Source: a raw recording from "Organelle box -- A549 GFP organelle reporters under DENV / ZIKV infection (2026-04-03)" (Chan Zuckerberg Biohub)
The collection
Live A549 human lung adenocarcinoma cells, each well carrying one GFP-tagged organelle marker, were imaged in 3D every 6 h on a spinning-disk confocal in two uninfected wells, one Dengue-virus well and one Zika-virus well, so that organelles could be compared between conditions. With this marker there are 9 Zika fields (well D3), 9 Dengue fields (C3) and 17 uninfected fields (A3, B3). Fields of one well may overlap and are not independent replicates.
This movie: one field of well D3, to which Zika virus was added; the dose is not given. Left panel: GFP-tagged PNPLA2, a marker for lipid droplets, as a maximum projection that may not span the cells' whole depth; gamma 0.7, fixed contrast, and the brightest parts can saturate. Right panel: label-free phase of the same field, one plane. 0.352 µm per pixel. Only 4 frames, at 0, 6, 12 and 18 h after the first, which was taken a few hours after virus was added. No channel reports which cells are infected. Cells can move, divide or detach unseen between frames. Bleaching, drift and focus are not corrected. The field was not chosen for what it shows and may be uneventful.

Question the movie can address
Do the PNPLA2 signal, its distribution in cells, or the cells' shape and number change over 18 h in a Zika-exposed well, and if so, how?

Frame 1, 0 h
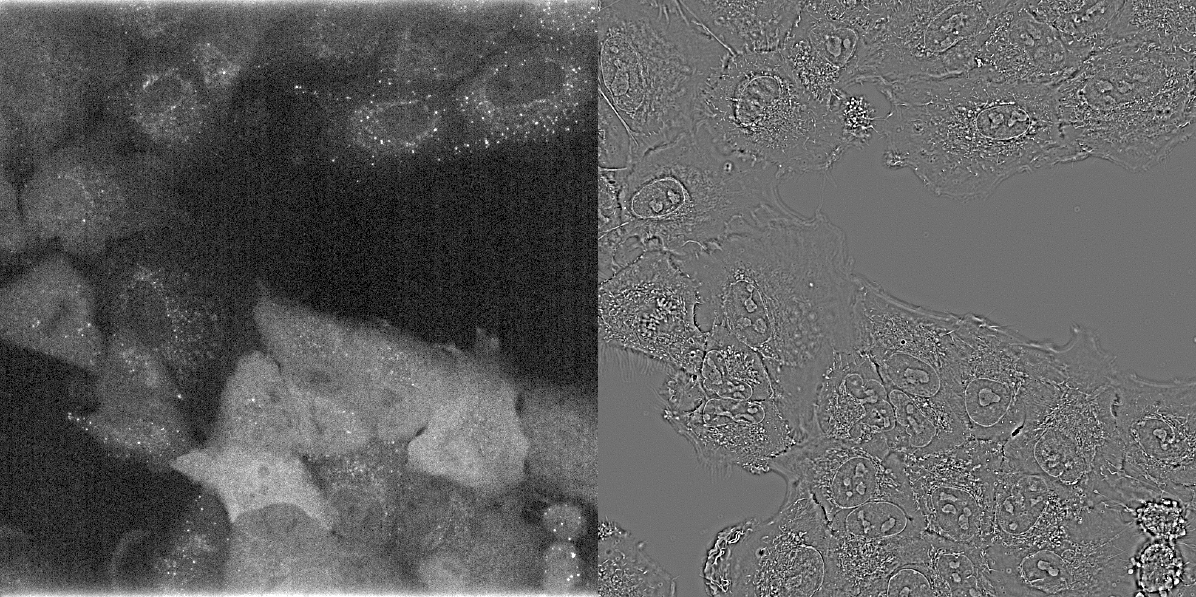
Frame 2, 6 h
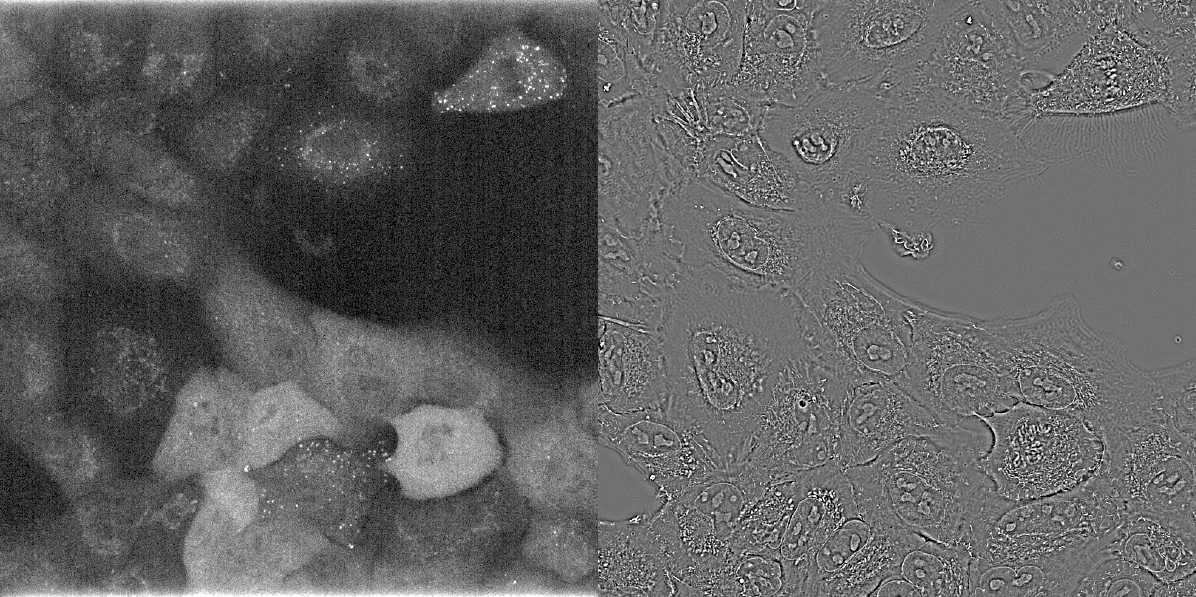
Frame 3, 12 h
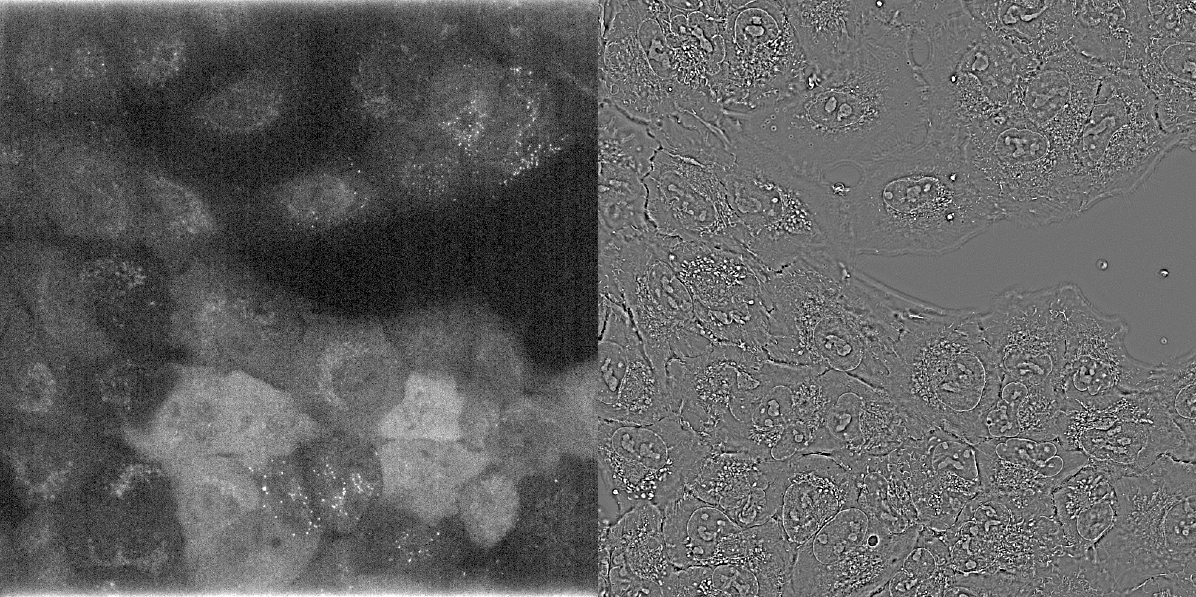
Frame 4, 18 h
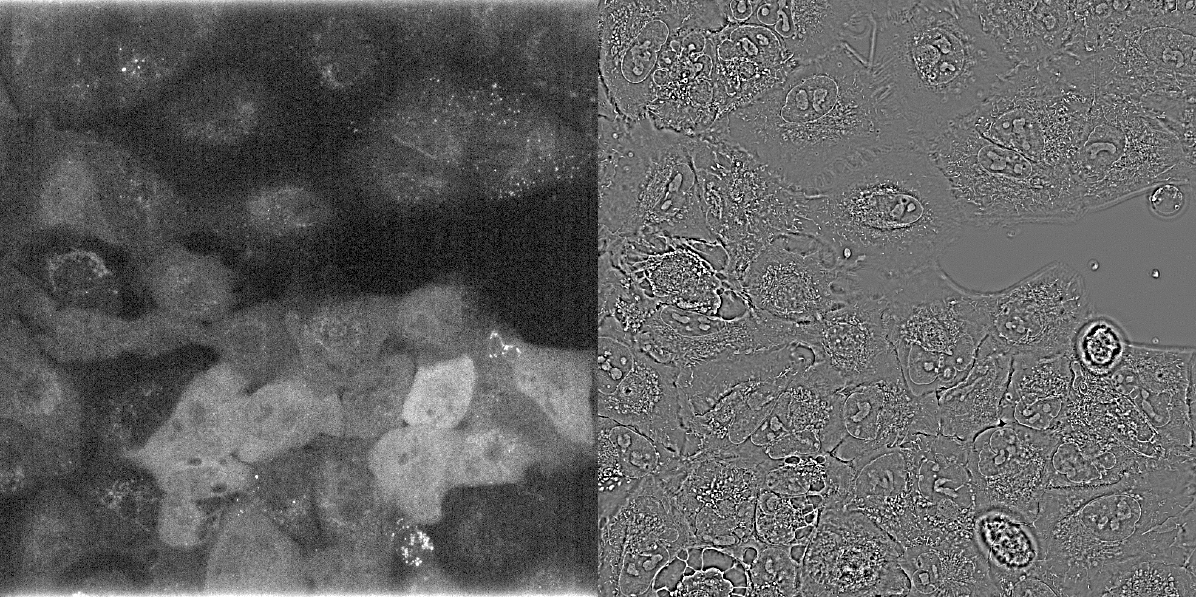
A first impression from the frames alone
Late cell contraction and refractility in a sheet that was still closing its gap. Seen: at 18 h two small cells have rounded up without visible condensed chromosomes and two others have drawn in to granular cores, while most neighbours stay spread with intact nuclei. My earlier counts gave 105 strongly refractile features here at 18 h, 84 and 102 in two other fields of this well, 120 in a Dengue field, and 15 and 19 in two uninfected fields, with overlapping early counts. Inference: scattered, near-simultaneous failure of a minority of cells fits early injury in asynchronously infected cells. Well stress, crowding and a focus shift that sharpens phase contrast remain possible, and the fields are not independent replicates.

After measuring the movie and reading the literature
Late cell collapse in virus wells, absent in controls
At the last time point 5 of roughly 40 cells in this Zika-exposed field had rounded up or shrunk to granular cores, a change also seen in the other two virus-exposed fields opened but in none of three virus-free fields; early virus damage is the likely but untested cause.

No channel shows infection or death, there is one well per virus, and no phase z-stack was available, so the cause of what follows is untested.

Through 12 h the cells of this Zika-exposed field spread, divide and close a gap. At 18 h most keep smooth nuclei, but 5 of roughly 40 have changed: two are small, refractile and round, without visible chromosomes and with clumped PNPLA2 puncta; two have drawn in to granular cores with taut strands and clear spaces; one is partly retracted. These were not seen at 12 h. The observation is confirmed.

By eye, the other Zika field has 4 such cells of roughly 40 and a Dengue field 2 of roughly 25; three uninfected fields have 0 of roughly 110. A refractile-object index at 18 h reads 37 and 40 in Zika, 15 in Dengue and 0, 1, 3 in uninfected. An uninfected field matched for local contrast and cover has 1 object against 37.

Several results go the other way. The Dengue index comes mostly from one thick edge cell already refractile earlier. Uninfected fields start at up to 17 because dividing and thick cells are refractile too. Raising uninfected contrast by half reaches Zika values. The second Zika field already had debris at 12 h. A mild rise outside the collapsed cells remains unexplained, and a small focus change at 18 h is possible. The shape changes themselves, visible in GFP also, are hard to attribute to focus, filtering or projection; the brightness of the droplet clumps may be a projection effect.

The smoothest clear spaces resemble open gap in phase and GFP, favouring retraction from the substrate, but the boxes were chosen by me and small round holes read well above gap, so vacuoles remain possible in those cells.

Early injury due to virus is the best reading, about 70%; well stress is about 20%. That the collapsed cells are the infected ones, or that infection was asynchronous, is not tested. The record reports no result. Rounding of Zika-infected A549 from about 24 h is published, whereas low-dose infection left wild-type A549 confluence unaffected for 6 days in another study; vacuolating Zika death is known in other cells. What is left as new is only the single-cell view. The practical point is that organelle comparisons at 18 h in this Zika well may include injured cells.

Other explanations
1. Well-level stress other than virus (medium, position, inoculum), about 20%. For: condition equals well. Against: both uninfected wells lack it and both virus wells have cases, though Dengue's are few.
2. Mitotic rounding. Explains round cells at 0-12 h and in uninfected fields. Against at 18 h: no chromosome figure in the two round cells and clumped droplet signal; under 10% for those two, lower for the retracted cores.
3. Focus or display contrast, about 5% for the collapsed cells, since these are changes of shape seen in GFP also; more open for the mild rise elsewhere in the field, which no z-stack was available to test.
4. Crowding or normal turnover, about 10%. Against: 0 of roughly 110 cells in uninfected fields covered .88-1.00.
5. Giant cytoplasmic vacuoles (paraptosis-like) in place of retraction gaps: about 30% for the bottom-edge cell, the small round holes near (215,490) and the Dengue cell at the top edge, whose outlines are convex; under 10% for the angular spaces at the left cell and in Zika 2. This is a rival for the form of injury, and not for its cause.

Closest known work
Nearest, PMC9431523 (opened): A549 with Zika MR766 followed by impedance and micrographs; impedance falls from about 24 hpi with more rounding, cells fully detached by about 60 hpi (MOI 1). Same cell line, virus and event. Left as new here: only a single-cell, label-free view with a lipid-droplet marker, of cores retracting in a largely intact sheet; no new principle.
PMC7349056 (opened): low-dose Zika did not lower confluence of wild-type A549 over 6 days; shrinkage and blebbing in RIG-I knockouts. Speaks against assuming injury by about a day whatever the strain and dose, which are not given here.
PMC6971992 (opened) and PMC7508361 (opened): ER-derived vacuoles and paraptosis-like death after Zika in other cells, citing Monel 2017, which was not available.
PMC7697661 and PMC6249643: search abstracts only, not opened; vacuoles in Zika-infected neural progenitors, and label-free phase imaging of other viruses' effects.

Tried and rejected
A first object count (unsmoothed, threshold 70) was zero everywhere and was discarded. Plain texture energy rises with time in uninfected fields too and does not discriminate. Shuffled unlabelled tiles of the most refractile spots: tiles 7, 38, 69, which I judged refractile and without chromosomes, were all Zika 18 h; 41 and 71, with clear spaces, were Dengue and Zika 18 h; but I had already seen the labelled frames, and the clearest retracted core of the main field (left cell) was not among the tiles, so this is weak support. A check also printed numbers for three folders found on disk that I had not opened (other3, other4, other8); they exceed the five-movie limit, their identity is unconfirmed, and they were not used. The Dengue index was rejected as support after finding that one thick edge cell carries it.
Processing: phase is one reconstructed plane of a filtered volume, so halo and edge brightness are partly a product of reconstruction and plane; it could exaggerate refractility but is unlikely to make strand-bounded cores whose outline GFP shares. The GFP maximum projection can pile up droplets from several depths, so bright clumps in round cells need not mean more PNPLA2, and can hide shallow holes. Frames 6 h apart cannot show speed or whether cells recover.

